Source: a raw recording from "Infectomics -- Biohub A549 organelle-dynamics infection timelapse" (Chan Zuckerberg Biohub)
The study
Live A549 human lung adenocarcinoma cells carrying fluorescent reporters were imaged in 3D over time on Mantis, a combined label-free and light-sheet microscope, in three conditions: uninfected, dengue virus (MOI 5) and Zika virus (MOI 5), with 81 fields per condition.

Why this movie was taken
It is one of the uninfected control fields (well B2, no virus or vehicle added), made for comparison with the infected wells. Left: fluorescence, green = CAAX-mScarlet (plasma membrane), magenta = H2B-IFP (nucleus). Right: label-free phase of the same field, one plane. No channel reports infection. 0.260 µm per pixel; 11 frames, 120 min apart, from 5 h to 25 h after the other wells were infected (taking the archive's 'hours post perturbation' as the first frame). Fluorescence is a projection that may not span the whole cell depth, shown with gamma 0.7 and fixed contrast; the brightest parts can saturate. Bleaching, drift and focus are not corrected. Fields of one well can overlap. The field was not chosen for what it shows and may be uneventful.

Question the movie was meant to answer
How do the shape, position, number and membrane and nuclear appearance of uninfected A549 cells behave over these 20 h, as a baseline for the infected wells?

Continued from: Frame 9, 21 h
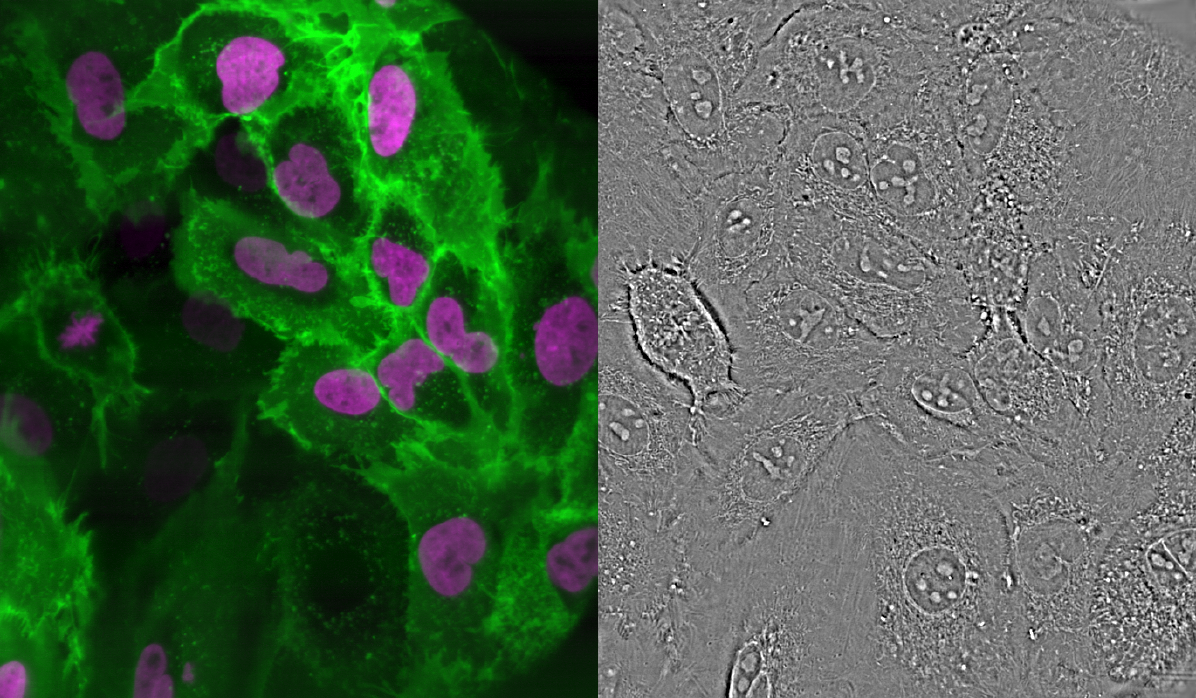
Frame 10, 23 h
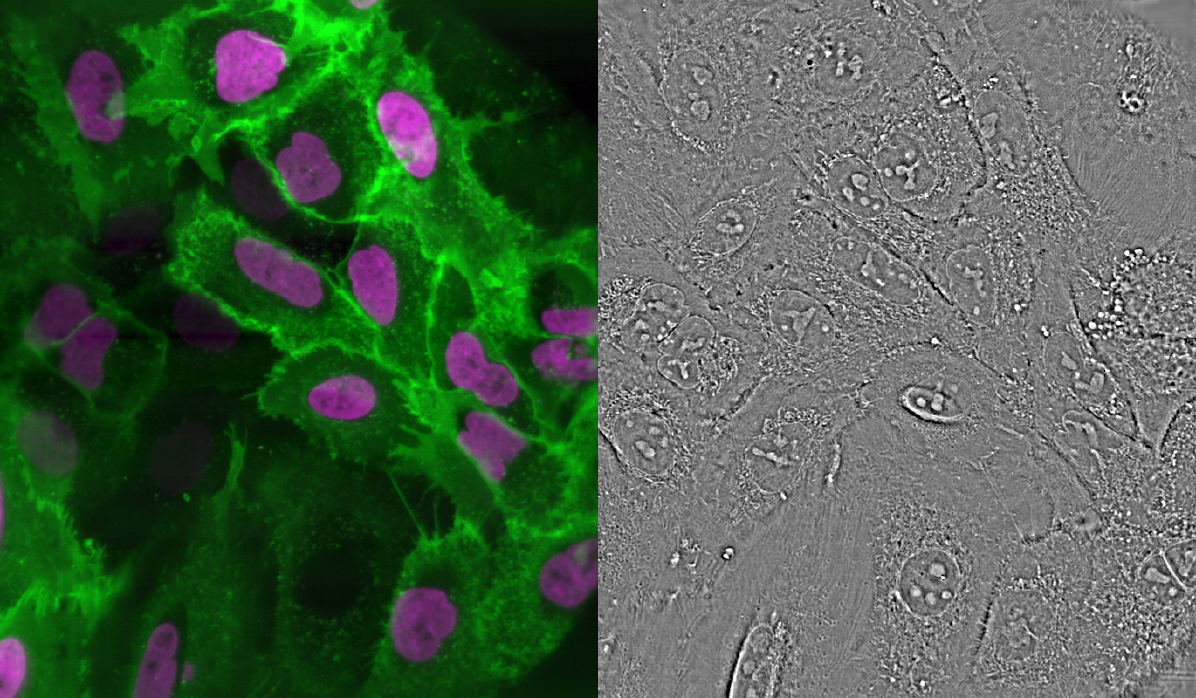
The cell in mitosis at 21 h has divided. Two H2B-IFP nuclei lie side by side at its site, parted by a thin CAAX-rich border, and nucleoli are back in both in phase. Segregation, cytokinesis and nuclear reassembly thus fitted within two hours again, and the daughters are already flattening: the sharp phase rim has gone.

Another division has very probably occurred unseen at the right margin. The large nucleus with micronucleus-like fragments there is replaced by two smaller nuclei on either side of a straight membrane, in thick, granular cells. Fragments lie beside both, and one is a rounded body set in a hollow of its nucleus. In HeLa cells, micronucleated cells that divide more often than not make daughters with additional micronuclei (PMC2851613). A neighbour moving in is less likely, but the field's edge cuts both cells.

The central daughters have separated and flattened. One nucleus is now a smooth oval in a broader cell; the other, still lobed, has moved down and away past the dumbbell nucleus, which keeps its waist. The smoothing fits re-expansion after division and relief of crowding. No clear death is seen.

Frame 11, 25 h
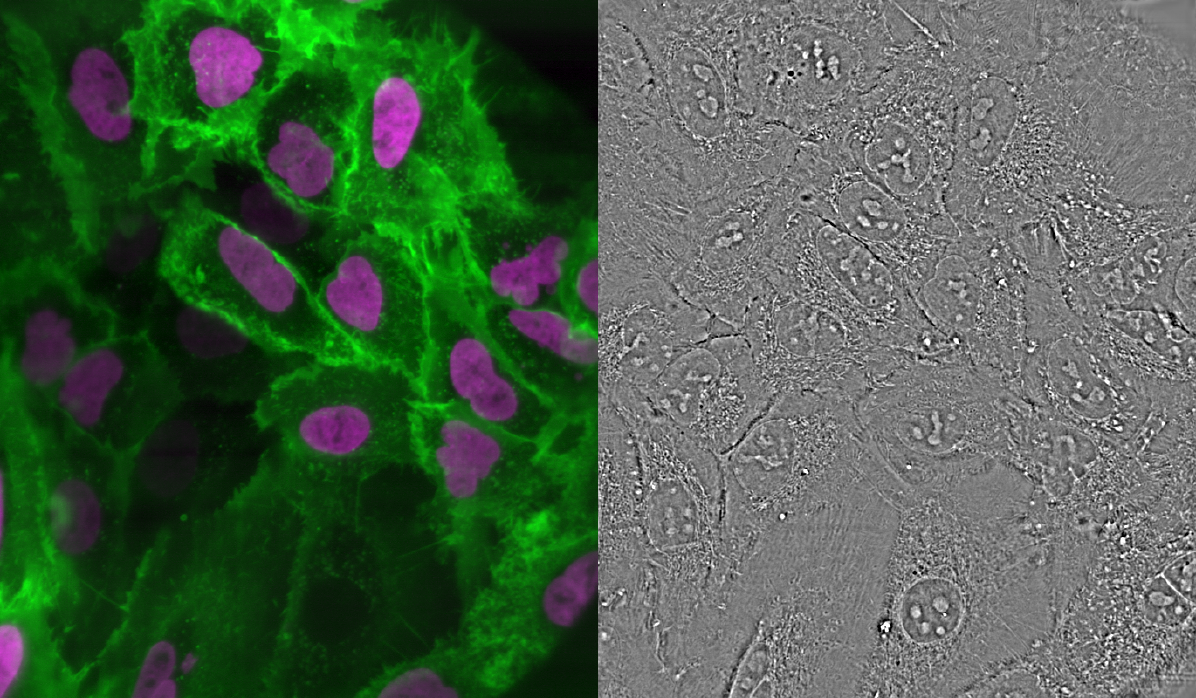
The thick granular cells at the right margin have flattened and moved inward, as daughters do in early interphase: their phase-bright granules are less heaped and nucleoli are clear. Both nuclei are now better seen; one is multilobed with several small H2B-positive fragments around it, and the elongated one beside it has fragments too. That fits a faulty division of the micronucleated cell. A third nucleus at the edge is probably a neighbour, since one was already entering there at 21 h. Decondensed chromatin and nucleoli argue against apoptosis.

The daughters of the mitosis seen at 21 h are moving apart in interphase, with their nuclear centres now about 15 µm apart. Above the centre, the cell with one of the brightest H2B-IFP signals has turned its nucleus upright and withdrawn its lower extension, leaving CAAX-rich strands, probably retraction fibres. The oval-nucleus cell below has lost its sharp phase rim, probably by flattening, while the dumbbell nucleus keeps its waist.

No mitosis or clear death is seen now. Over these 20 h, uninfected cells therefore divide, crawl and reshape strongly, and carry lobed nuclei and fragments without virus.

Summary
Uninfected A549 cells formed a crawling epithelial sheet in which adhesion, spreading and division continually reset cell and nuclear shape. CAAX-mScarlet showed ruffled seams, advancing edges and probable retraction fibres; H2B-IFP showed mostly interphase chromatin. Three cells were caught with condensed chromosomes, at 7, 11 and 21 h, and each had given way to interphase nuclei two hours later. The 11 h cell had weak H2B-IFP and stayed flat. Three more divisions very probably ran between frames: an edge cell between 5 and 7 h, whose daughters stayed joined by a thin H2B thread at 7 and 9 h; the central cell between 19 and 21 h; and a micronucleated cell between 21 and 23 h.

Between events, cells filled gaps, exchanged neighbours and crossed the field's borders. A long, CAAX-poor process at 11 h had mostly gone by 13 h. Nuclear notches and waists appeared and relaxed over two hours or more, probably as cytoskeletal forces and crowding changed, though rotation could contribute. No clear death was seen.

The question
This movie answers the question partly. Shape and position vary strongly: compare the 5, 15 and 25 h frames, the spindle and long process at 9–11 h, and the mitotic cells at 7, 11 and 21 h. Number looks broadly stable, with roughly two dozen H2B-visible nuclei at both ends, despite three observed and three probable divisions, because cells also left the field. Those crossings and weak reporters prevent a growth rate. Membrane signal moves between seams, spikes and trailing strands. Nuclei may be lobed, bridged by chromatin or accompanied by fragments without virus.

One field sampled every two hours, with insecure tracks and uncorrected intensity, cannot set normal ranges. Nor can it show which features differ in infected wells.

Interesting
1. Chromatin errors arose or persisted without virus. One fragment stayed near its probable parent nucleus from 5 to 25 h without a seen mitosis. A second micronucleated cell very probably divided and left two nuclei with fragments, one multilobed; in HeLa cells dividing micronucleated cells often yield additional micronuclei (PMC2851613). The edge sisters' H2B thread is probably a chromatin bridge. Confidence is good for the fragments, moderate for the lineages, which the field's edge cuts. Lamin, cGAS and DNA staining with faster 3D imaging would test envelope integrity and innate sensing, relevant to a virus comparison.

2. The cell almost lacking H2B-IFP never visibly divided and kept compact, round nucleoli, while moving about 25 µm net in 20 h. Reporter absence is clear; arrest or reduced ribosomal RNA synthesis is a guess, since 20 h may be less than one cycle. EdU, p21 and nascent-rRNA labelling would test it.

3. The left sister's nuclear waist, about 0.83 of the lobe width at 13–15 h, nearly vanished at 17 h and returned only shallowly, to about 0.9, from 19 to 25 h, suggesting partly reversible deformation. Confidence is moderate. Faster 3D imaging with actin and lamin markers, plus acute myosin inhibition, would separate force from rotation.

